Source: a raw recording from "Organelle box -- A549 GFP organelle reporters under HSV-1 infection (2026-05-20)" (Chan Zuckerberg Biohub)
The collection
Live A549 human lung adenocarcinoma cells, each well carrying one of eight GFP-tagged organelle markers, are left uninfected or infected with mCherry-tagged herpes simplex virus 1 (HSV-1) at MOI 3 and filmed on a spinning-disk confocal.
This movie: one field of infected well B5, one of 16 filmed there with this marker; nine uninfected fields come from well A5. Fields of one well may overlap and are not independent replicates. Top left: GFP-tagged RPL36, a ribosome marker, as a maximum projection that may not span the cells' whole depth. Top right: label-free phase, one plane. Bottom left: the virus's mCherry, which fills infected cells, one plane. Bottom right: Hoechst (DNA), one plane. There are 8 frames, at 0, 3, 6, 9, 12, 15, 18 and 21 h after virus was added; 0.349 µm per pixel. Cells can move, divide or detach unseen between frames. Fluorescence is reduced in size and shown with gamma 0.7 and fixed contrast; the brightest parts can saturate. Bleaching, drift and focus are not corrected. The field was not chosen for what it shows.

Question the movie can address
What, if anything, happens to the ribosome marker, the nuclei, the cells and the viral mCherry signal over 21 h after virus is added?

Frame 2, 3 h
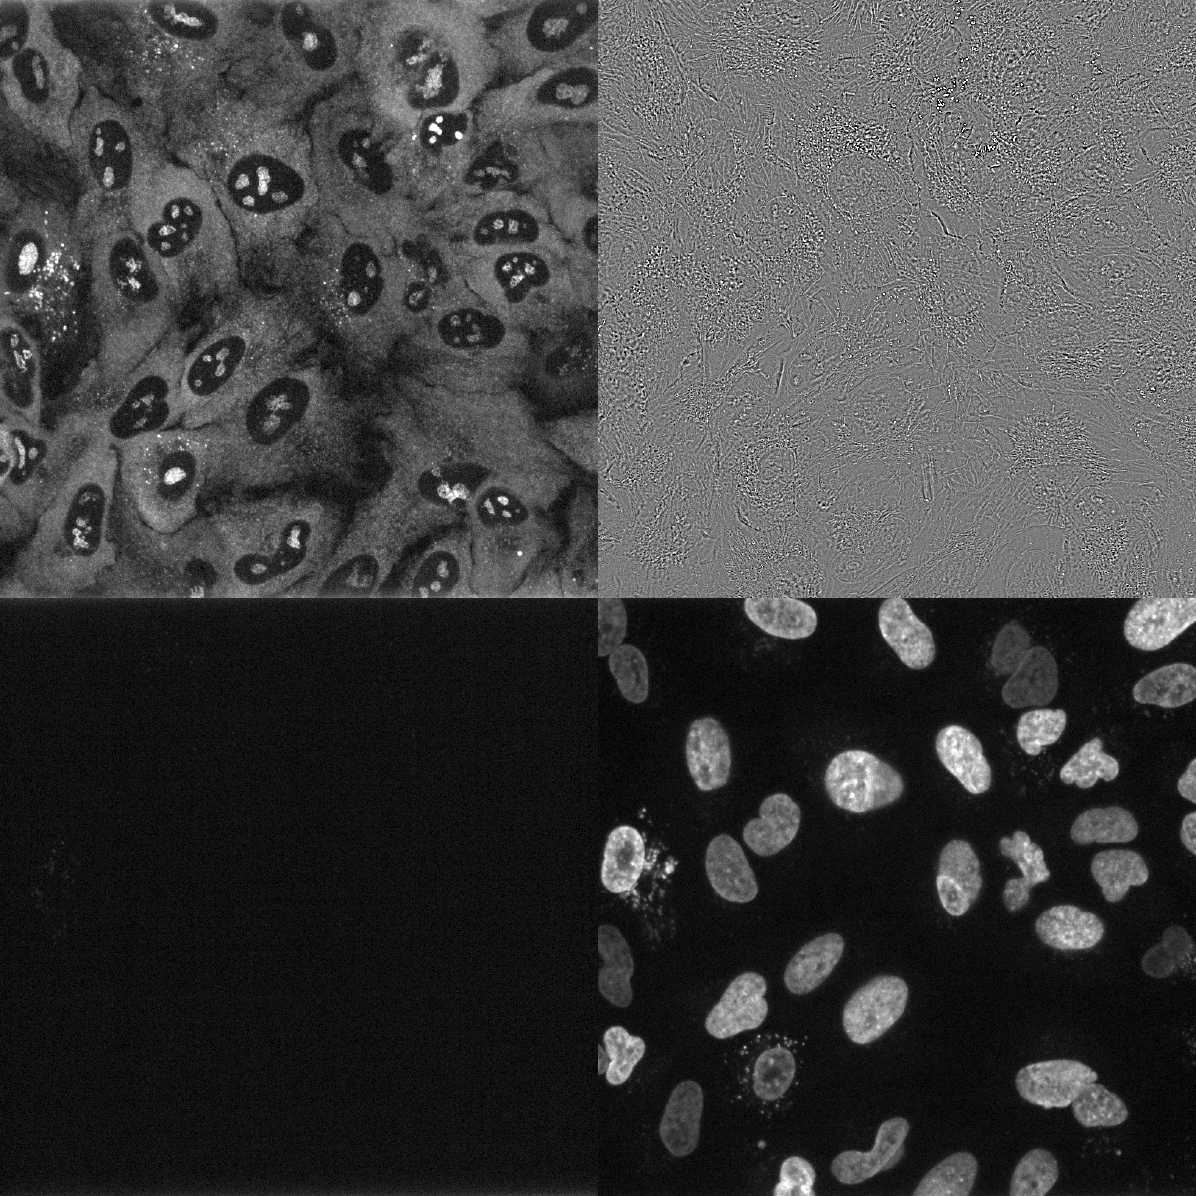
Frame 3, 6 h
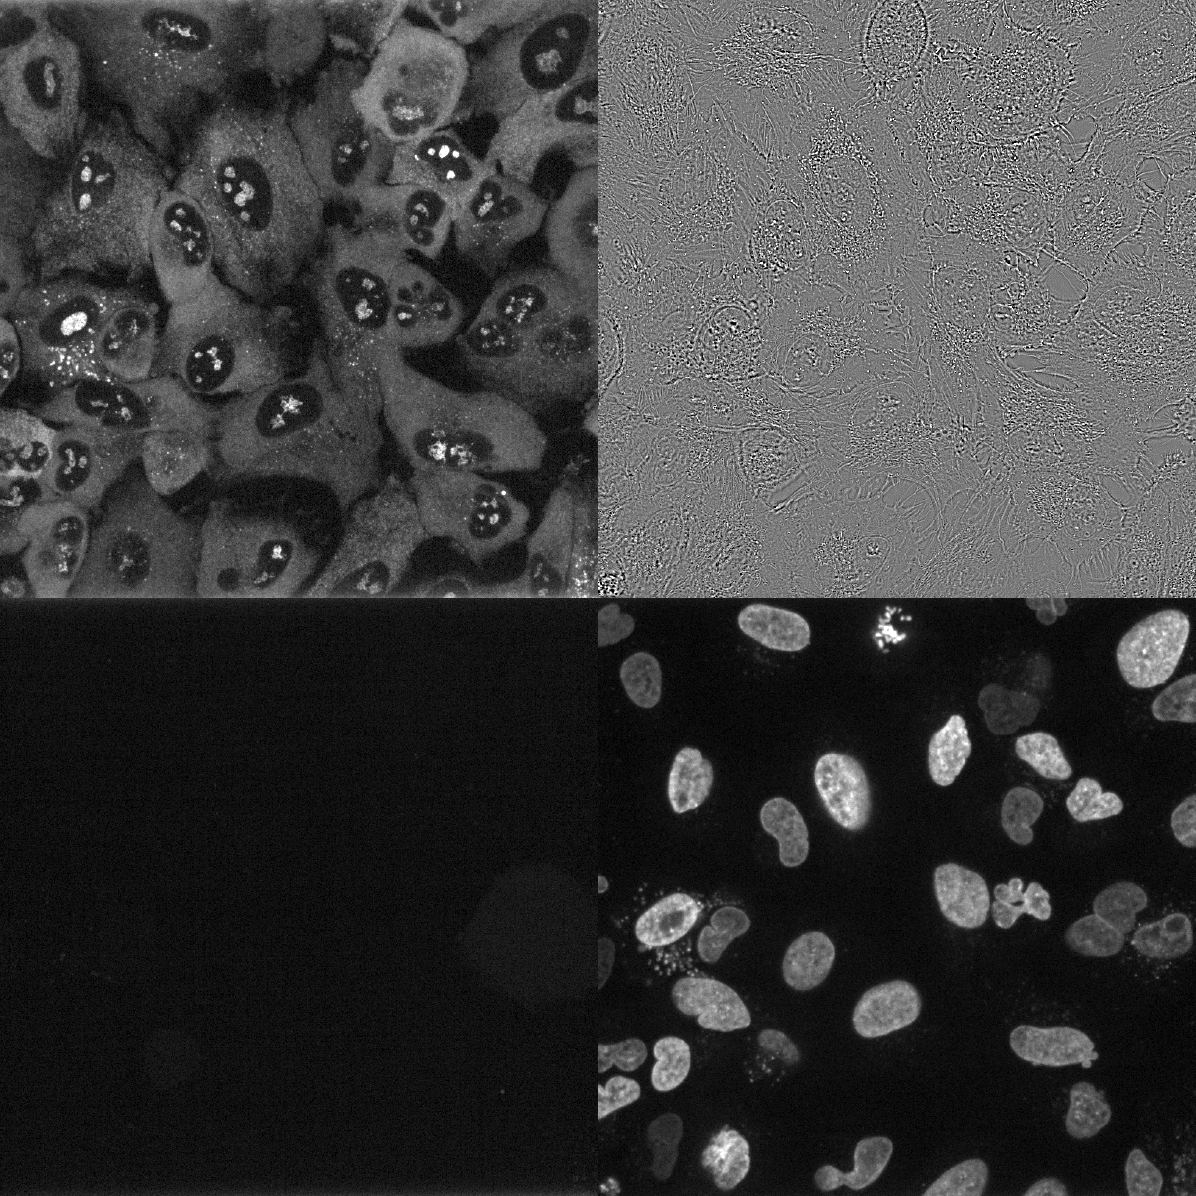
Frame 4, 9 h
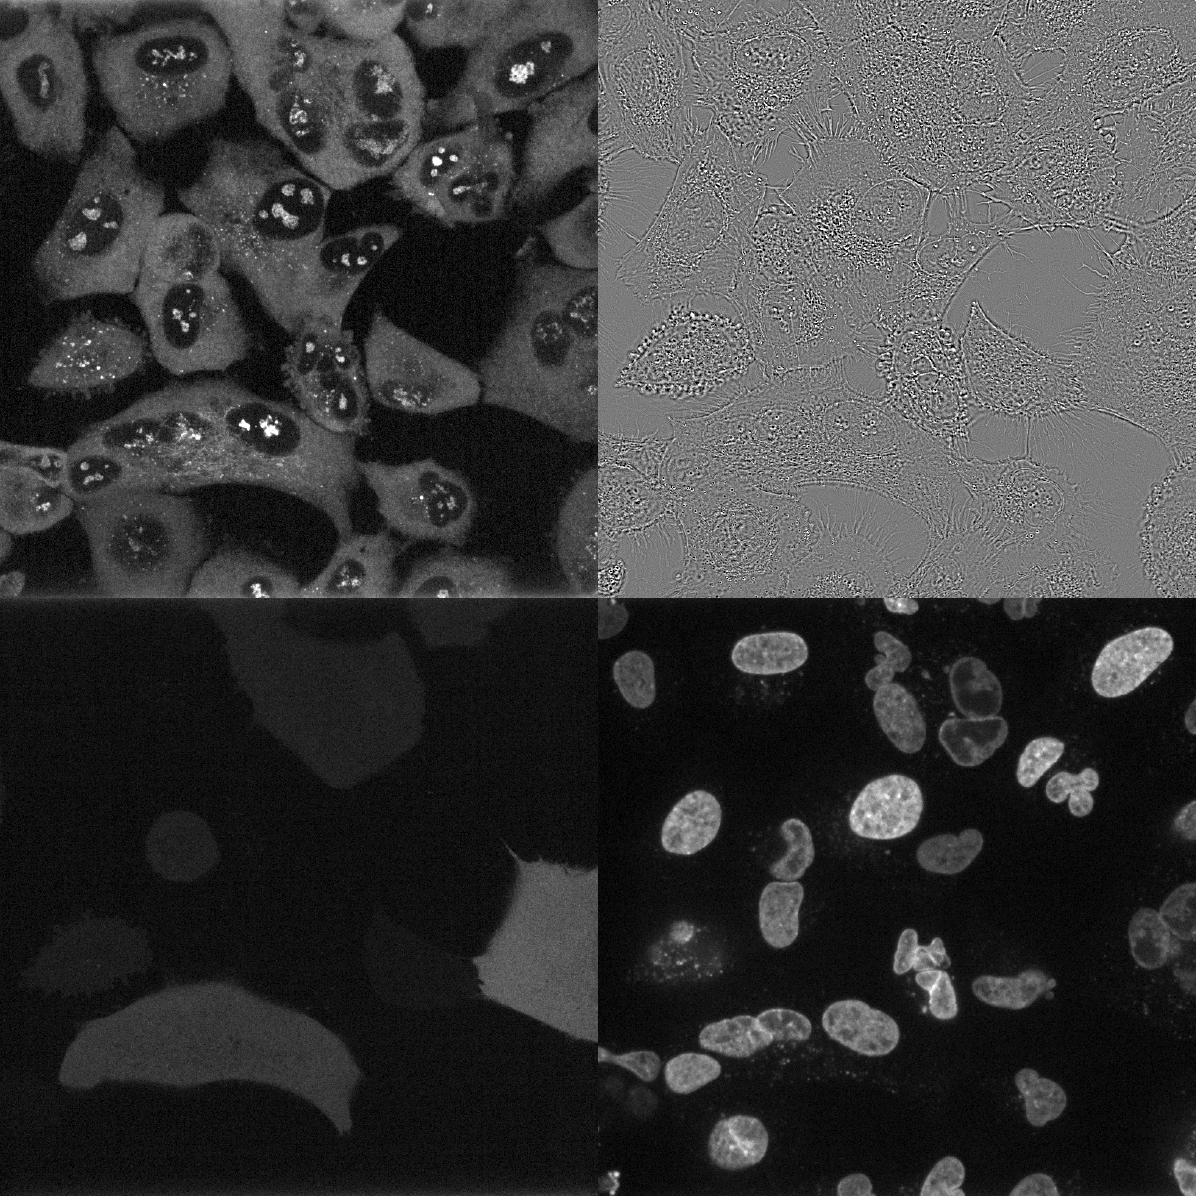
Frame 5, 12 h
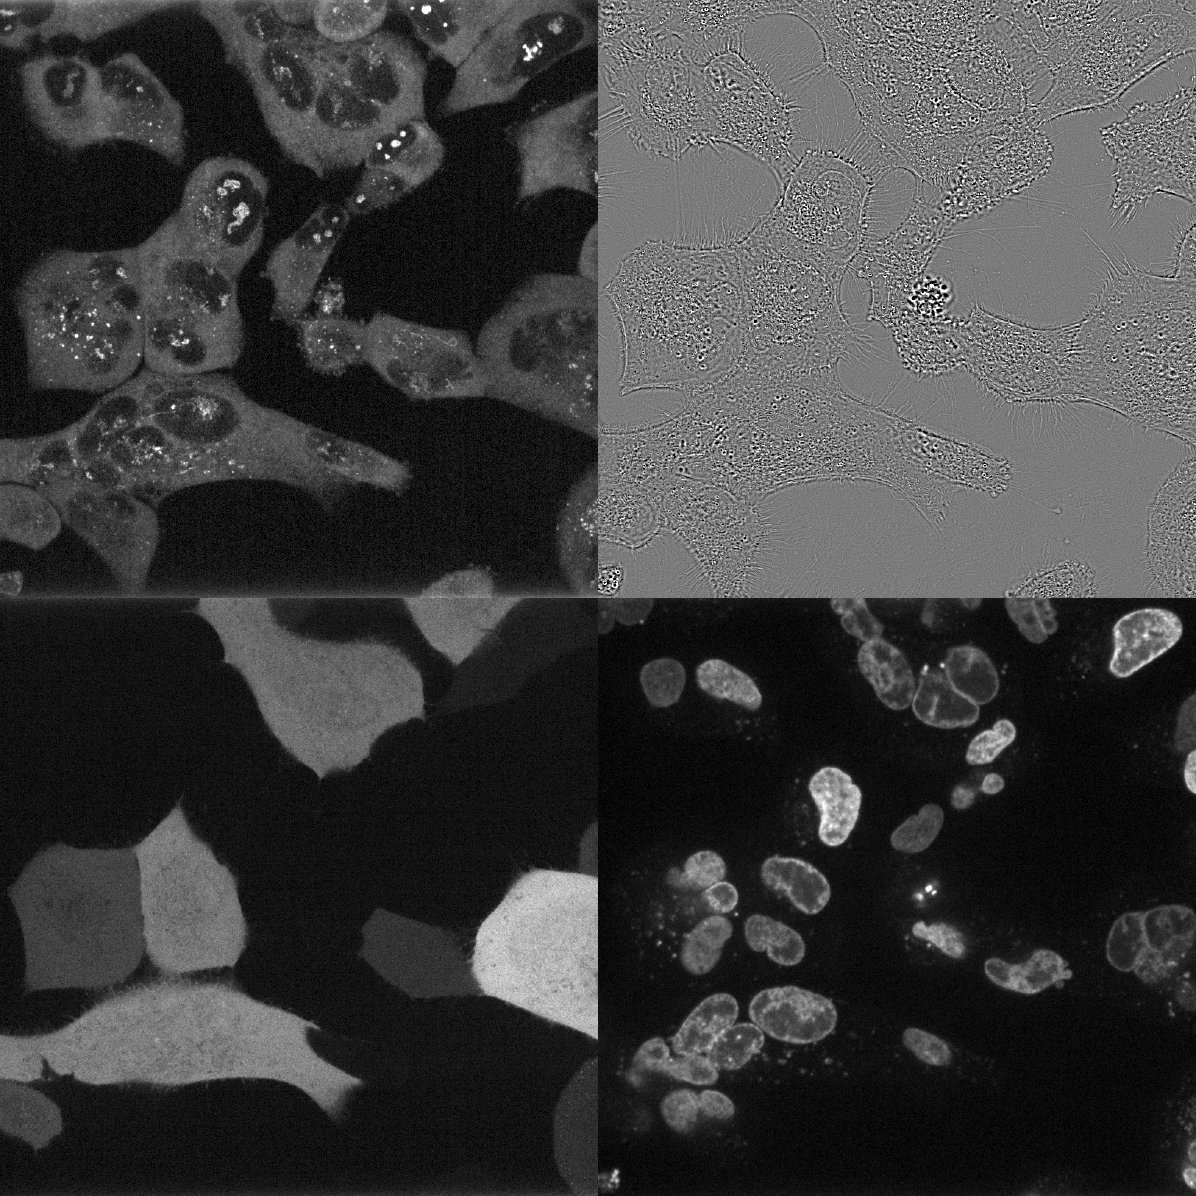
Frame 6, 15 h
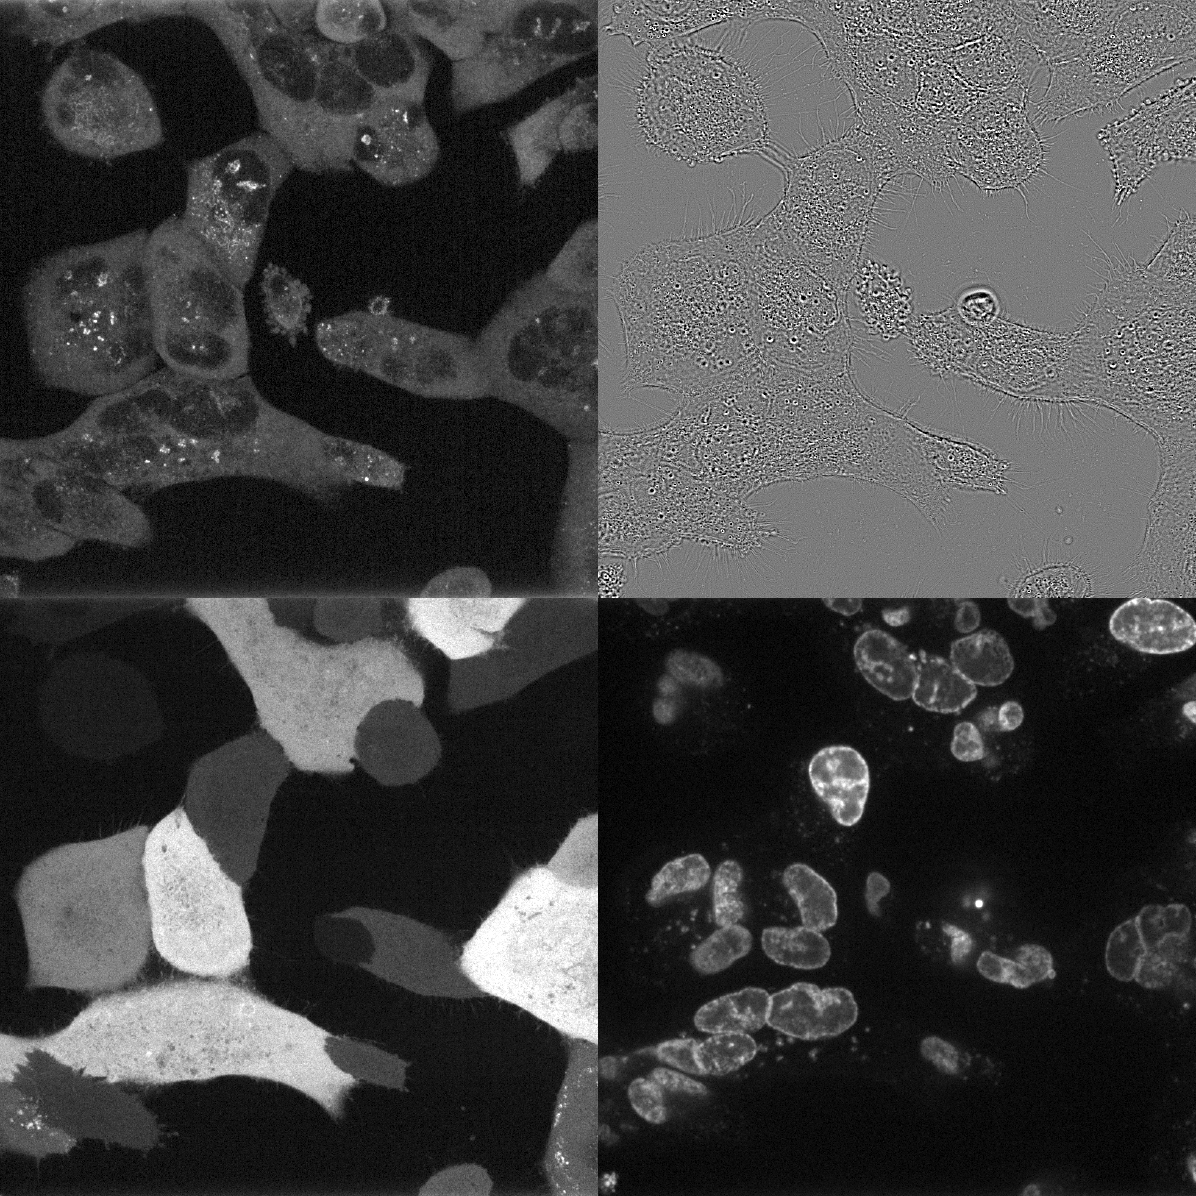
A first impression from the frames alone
Near-synchronous sheet retraction precedes asynchronous viral expression and then stops. Seen: borders sharpen and gaps open at 6 h when mCherry is barely detectable, gaps widen around positive and negative cells by 9-12 h, and the notes measured no further growth afterwards although mCherry keeps rising. The notes also report uninfected fields closing their gaps. Inference: retraction follows a shared early trigger, such as entry, immediate-early genes, a secreted signal or inoculum, rather than accumulated reporter or late proteins.

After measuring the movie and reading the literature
Infected cells pull apart before reporter appears
In one herpes-infected well, gaps open between lung cells from 3 to 12 hours, around most cells before their red virus reporter is visible; since nearly all remaining cells turn red later, the simplest reading is ordinary early virus damage seen ahead of a slow reporter.

What would settle this is missing: there is no stain for early viral proteins, no inactivated-virus or mock-inoculum well, and one picture per 3 h. The movies can show order, not cause, and the four infected fields come from one well.

Order is clear. The A549 sheet is closed at 0 and 3 h, its margins draw in by 6 h, and cells stand as islands by 12 h. Pooled over four infected fields, reporter-dark nuclei with a substantial gap nearby go from 30 of 138 at 3 h to 64 of 133 at 6 h and 89 of 107 at 9 h; in two uninfected fields the counts are 13 of 49, 13 of 50 and 9 of 57. Red nuclei are no more exposed, 28 of 36 at 9 h. So sheet opening precedes visible mCherry around most cells. This scores neighbourhoods, not each cell's own outline.

The gaps are not made by the projection alone: phase texture is low in them at 9 h. At 6 h the narrow gaps in main and B12 still carry texture, so they may partly be thin margin; those in B8 and B2 look empty.

'Near-synchronous' is too strong: in the main field 11 of 42 nuclei are affected at 6 h and 27 of 34 at 9 h. The halt depends on the measure. GFP gaps in B12 and B8 grow to 21 and 18 h, but late GFP gaps contain mCherry-positive area, 42% in main at 21 h. Without it, all four fields level off or fall after 12-15 h. That area could be thin margin or glow.

Were the dark cells uninfected? Probably not. By 21 h, 133 of 142 remaining nuclei are in red cells. Five dark retracted cells or groups in B2 were followed by eye; all five held red cells by 18 h, three of them at least partly by 12-15 h. Early ones were most likely hit by the inoculum (inference); the two late ones could be second-round infections. MOI 3 predicts about 95% infected.

Several results cut the other way. B8 did not open further from 6 to 9 h and did not close at 0-3 h. Area per nucleus falls in uninfected fields too, by 21 h. At 6 h gaps are larger near red cells in main and B2, on 3 and 4 red nuclei; at 9 h this holds only in B12. A bystander signal or inoculum effect is therefore not excluded.

The nearest paper I opened reports HSV-1 cytopathic effect in HeLa from 8-10 h. Reporter onset varying by hours is known, as are subcellular reorganisation from 6 h, and cytoplasmic ICP0 after 5 h. What remains is the measured order in A549: real in this well, most simply early virus damage ahead of a late reporter.

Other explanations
1. Inoculum or medium effect, or entry without viral gene expression (about 10%). For: dark cells affected in all four fields; B8 gap does not close at 0-3 h (28.9, 28.3%) when uninfected fields close by 10 points. Against: B12 (16->8%) and B2 (20->16%) still close at 0-3 h. A mock inoculum is not documented.
2. Secreted or neighbour-driven contraction of uninfected bystanders (about 9%). For: at 6 h gap is larger nearer red cells in main (rho -0.54) and B2 (-0.56), with only 3 and 4 red nuclei, and in B12 at 9 h (-0.47). Against: B12 at 6 h is weak (-0.24, p 0.11); 9 h values are 0.07, 0.32 and 0.29 in main, B2 and B8; B8 opened at 6 h with 0 of 25 nuclei red.
3. Detachment, fusion or drift alone (about 5%). For: multinucleate red cells, lost cells, a 49 px shift in main at 12 h. Against: B2 is nearly drift-free to 9 h (2 px or less) with 32, 29, 28 nuclei at 3, 6, 9 h while gap goes 16->56%.
4. Projection, threshold, bleaching or phototoxicity (about 1%). Against: phase shows the 9 h gaps largely empty and uninfected fields under the same imaging close. It does affect the late plateau and the narrow 6 h gaps in main and B12.

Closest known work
Nearest: PMC6249643 (opened, passages read): HeLa, HSV-1-GFP under CMV promoter, MOI 10, label-free tomography; cytopathic effect from 8-10 h. Same: live HSV-1 shape change with a reporter virus. Differs: later onset, another cell line; no comparison of retraction with reporter onset in the passages read. Left as new: only the measured order, gap opening before visible mCherry in A549, in one well.
PMC5671993 (opened, passages): mCherry HSV-1, MOI 5, Vero; onset varies by more than 3 h between cells. Explains the reporter spread; no retraction in the passages read.
PMC6570482 (opened, passages): ICP4-YFP live imaging in fibroblasts; variable onset and abortive cells. No retraction in the passages read.
PMC10374626 (opened, passages): fixed HeLa, HSV-1-induced subcellular reorganisation from 6 h; A549 also used. Not gap opening.
PMC2882321 (opened, passages): title reports ICP0 dismantling microtubules; high ICP0 in the cytoplasm after 5 h in Vero. Candidate cause, untested here.
PMC13431605 (opened, passages): HSV-1 raises F-actin at 6 h and lowers it at 12 h. Candidate cause, untested here.

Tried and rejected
GFP cut-off effect: three cut-offs agree. Reporter cut-off effect: 8.5, 15, 40 agree; 5 unusable. Projection effect on early gaps: phase rejects it at 9 h, but not fully at 6 h in main and B12. Drift: B2 rejects it. Retraction confined to red cells: rejected, 89/107 dark against 28/36 red at 9 h. Neighbour signalling: inconsistent. My own first claim that the halt at 12 h is peculiar to the main field: withdrawn, because late GFP gaps include mCherry-positive area and the corrected gap levels off near 12-15 h in all four fields. Automatic single-cell tracking was not attempted; five B2 cells or groups were followed by eye.

